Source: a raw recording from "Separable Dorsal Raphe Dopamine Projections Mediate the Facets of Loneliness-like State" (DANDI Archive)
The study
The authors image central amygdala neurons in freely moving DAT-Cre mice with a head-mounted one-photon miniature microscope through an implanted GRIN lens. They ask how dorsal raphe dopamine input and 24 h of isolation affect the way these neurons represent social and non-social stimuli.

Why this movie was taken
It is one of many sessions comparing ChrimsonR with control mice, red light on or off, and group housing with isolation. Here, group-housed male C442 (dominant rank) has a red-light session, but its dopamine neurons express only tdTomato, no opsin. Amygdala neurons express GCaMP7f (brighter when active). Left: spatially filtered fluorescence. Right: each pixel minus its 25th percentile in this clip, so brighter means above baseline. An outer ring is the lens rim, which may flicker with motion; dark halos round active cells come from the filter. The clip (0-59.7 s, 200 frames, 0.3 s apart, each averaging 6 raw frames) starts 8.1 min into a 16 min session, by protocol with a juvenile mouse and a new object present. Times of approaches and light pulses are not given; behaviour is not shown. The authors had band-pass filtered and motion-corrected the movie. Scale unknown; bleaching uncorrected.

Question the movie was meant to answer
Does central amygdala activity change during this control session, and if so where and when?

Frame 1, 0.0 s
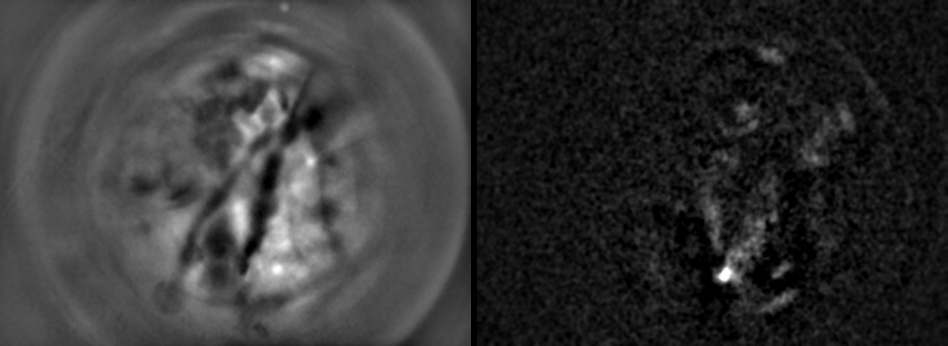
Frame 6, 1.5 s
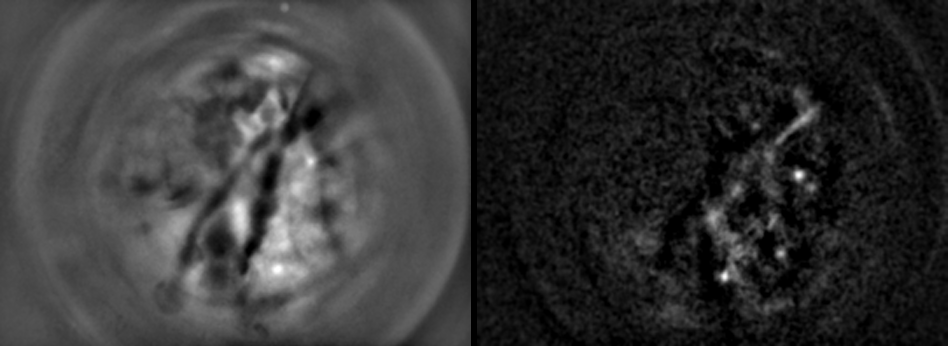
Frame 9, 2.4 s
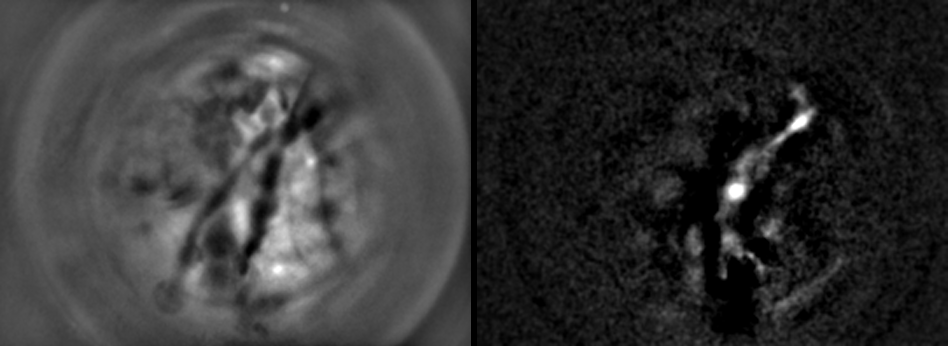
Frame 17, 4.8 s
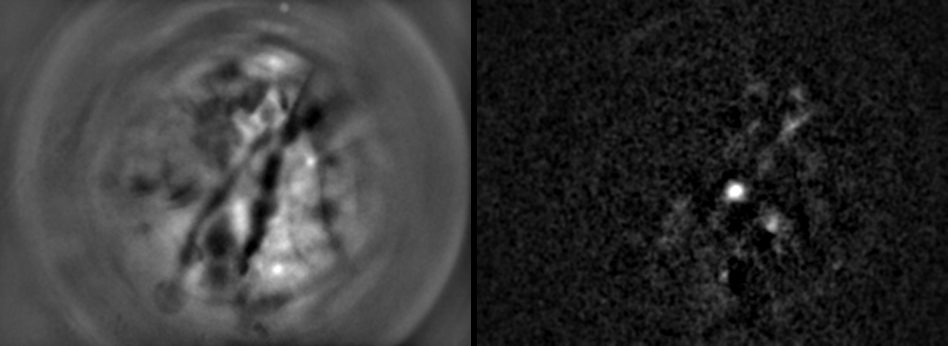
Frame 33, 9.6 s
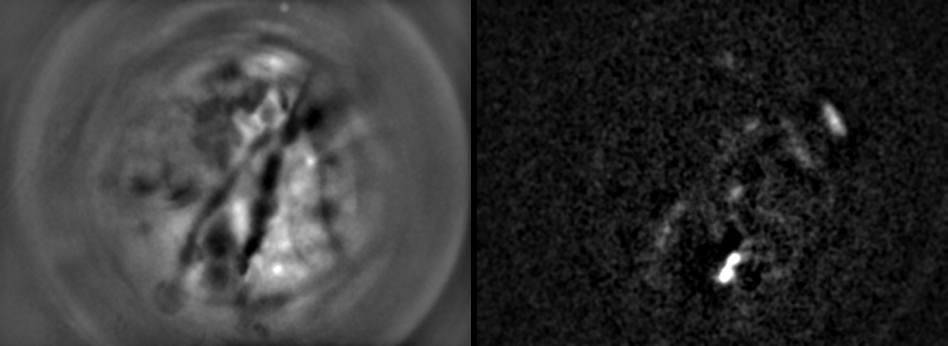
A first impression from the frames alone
The vessel-side streak appears before and with the mid-vessel cell's burst, but is absent from later darkening episodes. Seen: a thin straight streak is present at 1.5 s, when the cell is still faint. It joins the cell through a band by 2.4-3.3 s and has mostly faded by 4.8 s while the cell stays bright. Strong vessel-side darkening at 18.6, 28.2, 47.7 and 57.3-57.9 s comes without this streak in the sampled frames, so a movement that recurs identically does not explain it well. Inference: it could be a calcium-filled process of that cell, with the dendrite preceding and clearing before the soma. It could also be a local vessel response tied to that cell, or a unique focus shift. Known: thin processes tend to clear calcium faster than somata.

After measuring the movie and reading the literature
A thin process lights up with a neuron
Once in a one-minute recording from a mouse's central amygdala, a thin line beside a blood vessel lit up together with a round cell and faded sooner, as a nerve-cell branch would, but the line's bright end can also light up alone, so it may belong to a second cell.

The test that matters most cannot be run: the round cell bursts once in this clip and never clearly in the one comparable clip, so whether the line accompanies every burst is unknown. A second test came out against a simple one-cell reading. In the same mouse after isolation, a compact body at the line's bright end fires three times, and in none of the three does the line or the round cell follow, although a proportional response would have been easily seen.

What is seen is nevertheless real. In the first six seconds a thin line beside the upper main vessel brightens, continues through a weaker band and meets a round cell lying against the vessel. Its signal stands about 25 robust deviations above noise; nothing later exceeds 2.6. None of seven later darkening episodes shows it.

Movement explains it poorly. The estimated shift was a tenth of a pixel and predicts almost no tip change. Injected shifts were recovered, and none up to six pixels, nor blur, reproduced the pattern. Yet darkening and contrast change were at their greatest during the streak, and an axial shift exposing something unseen cannot be excluded. Averaging, baseline subtraction and filtering would not draw a bright line, but averaging blurs timing to 0.3 s and the one-minute excerpt leaves one event.

'Before' needs softening. Scaled to its own peak, the line reaches half height about 0.4 s before the cell. But both have left baseline by frame 5, and the line clears in about 2 s against 4.5 s for the cell. A faster-clearing compartment reaches half height sooner under the same drive. Allowing for that, the best lag is 0.2 s and zero lag fits nearly as well. The apparent order from the far end to the cell depends on which spot of the tip is measured. No dendritic origin of the burst is shown.

I favour a process of the round cell, filled with calcium during one burst, at 50%. Two structures active together, one of them a cell at the bright end, stand at 35%; near-coincident firing of separate bodies is not rare in the other session. Motion, vessel and optics share the rest. That the line belongs to this cell, and is a dendrite, is inferred.

The nearest paper I opened, PMC6974354, reports highly correlated soma and dendrite signals with slower somatic kinetics in cortex. What is left as new is one probable example in the central amygdala. The source paper analyses whole cells, and the passages I searched do not discuss processes. The finding says nothing about dopamine input or isolation. The unaveraged full session could settle it.

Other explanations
1. Two structures: a second neuron at the bright end, with its own process, active nearly together with the round cell. About 35%. For: in rec_16122126 a compact body at that position (local match r 0.88) fires at frames 24, 122, 149 (10.7, 5.7, 7.9; half decay 0.6-0.9 s). If line and cell had scaled with it, expected z was 13.0, 6.9, 9.6 for the line and 29, 16, 22 for the cell; observed -0.2, 0.6, 0.1 and 0.0, 1.7, -0.5. Coincidence is not rare: 4 of 21 body-by-event pairs there fell within 2 frames (a rough count). Against: continuity into the cell, and the tip is never active alone in the main clip. Focus may differ between sessions, and a local branch event could look the same.
2. Movement or focus shift. About 5%. For: deepest darkening at the same time; frame 9 shift ranks 6th of 200; contrast coefficient -0.0205 at frame 10, beyond the later minimum of -0.0151. Against: shift about 0.1 px; predicted tip change 0.03 against 4.66; local R2 at most 0.10. Injected 0.5-2 px shifts were recovered to about 0.2 px. A 2-4 px shift can brighten the tip by 2.5-4.5, but not in this pattern (best r 0.31; blur r about 0). An axial shift exposing an unseen object cannot be modelled.
3. Local vessel response. About 5%. Against: it starts with the cell (1.1-1.3 s), and the line runs beside or across the vessel rather than filling it.
4. Lens aberration stretching a cell. About 5%. Peripheral cells are stretched tangentially; this line is within about 10 degrees of radial.
The darkening's own cause (filter halo, contrast, blood) is unresolved.

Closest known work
Nearest: PMC6974354 (opened by search passages): V1 layer 5 neurons, GCaMP6s; soma, trunk and tuft transients highly correlated, rise and decay slower in the soma than in dendrites. Same: both signatures. Differs: two-photon, reconstructed neurons, many events, cortex. Left as new: only one probable instance in central amygdala of a freely moving mouse by one-photon imaging.
PMC6664352 (opened): review; larger somatic volume should slow calcium decay relative to the proximal dendrite.
PMC6821494 (opened): most dendritic transients coincide with global events, and decay differs between soma and dendrite; motor cortex, two-photon.
PMC4166350 (opened): amygdala spiny neurons support dendritic NMDA spikes; no central-amygdala in vivo onset order in the passages read.
PMC13475495 (abstract only): CA3 dendritic calcium generally synchronous with the soma in navigating mice.
No central-amygdala in vivo soma-dendrite report found; the search covers titles and abstracts only.

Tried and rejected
- In-plane shift, zoom, rotation, focus and contrast regression outside the streak: does not predict it; positive control recovers injected shifts.
- Local shift and focus fit: R2 0.04-0.10. Blur: r about 0.
- Second burst of the cell or second streak in frames 26-200: none.
- Coupling of tip and cell outside the event: r -0.04; uninformative because both are silent.
- Repeat in the isolated session: z 8.5 at frame 24 is the tip body alone; without the tip, -0.2, where a main-sized event would add 9.5.
- Far-end-first spread along the line: suggested by a check, not robust to ROI in a check.
- Not possible: onset order in unaveraged frames; rest of the session.

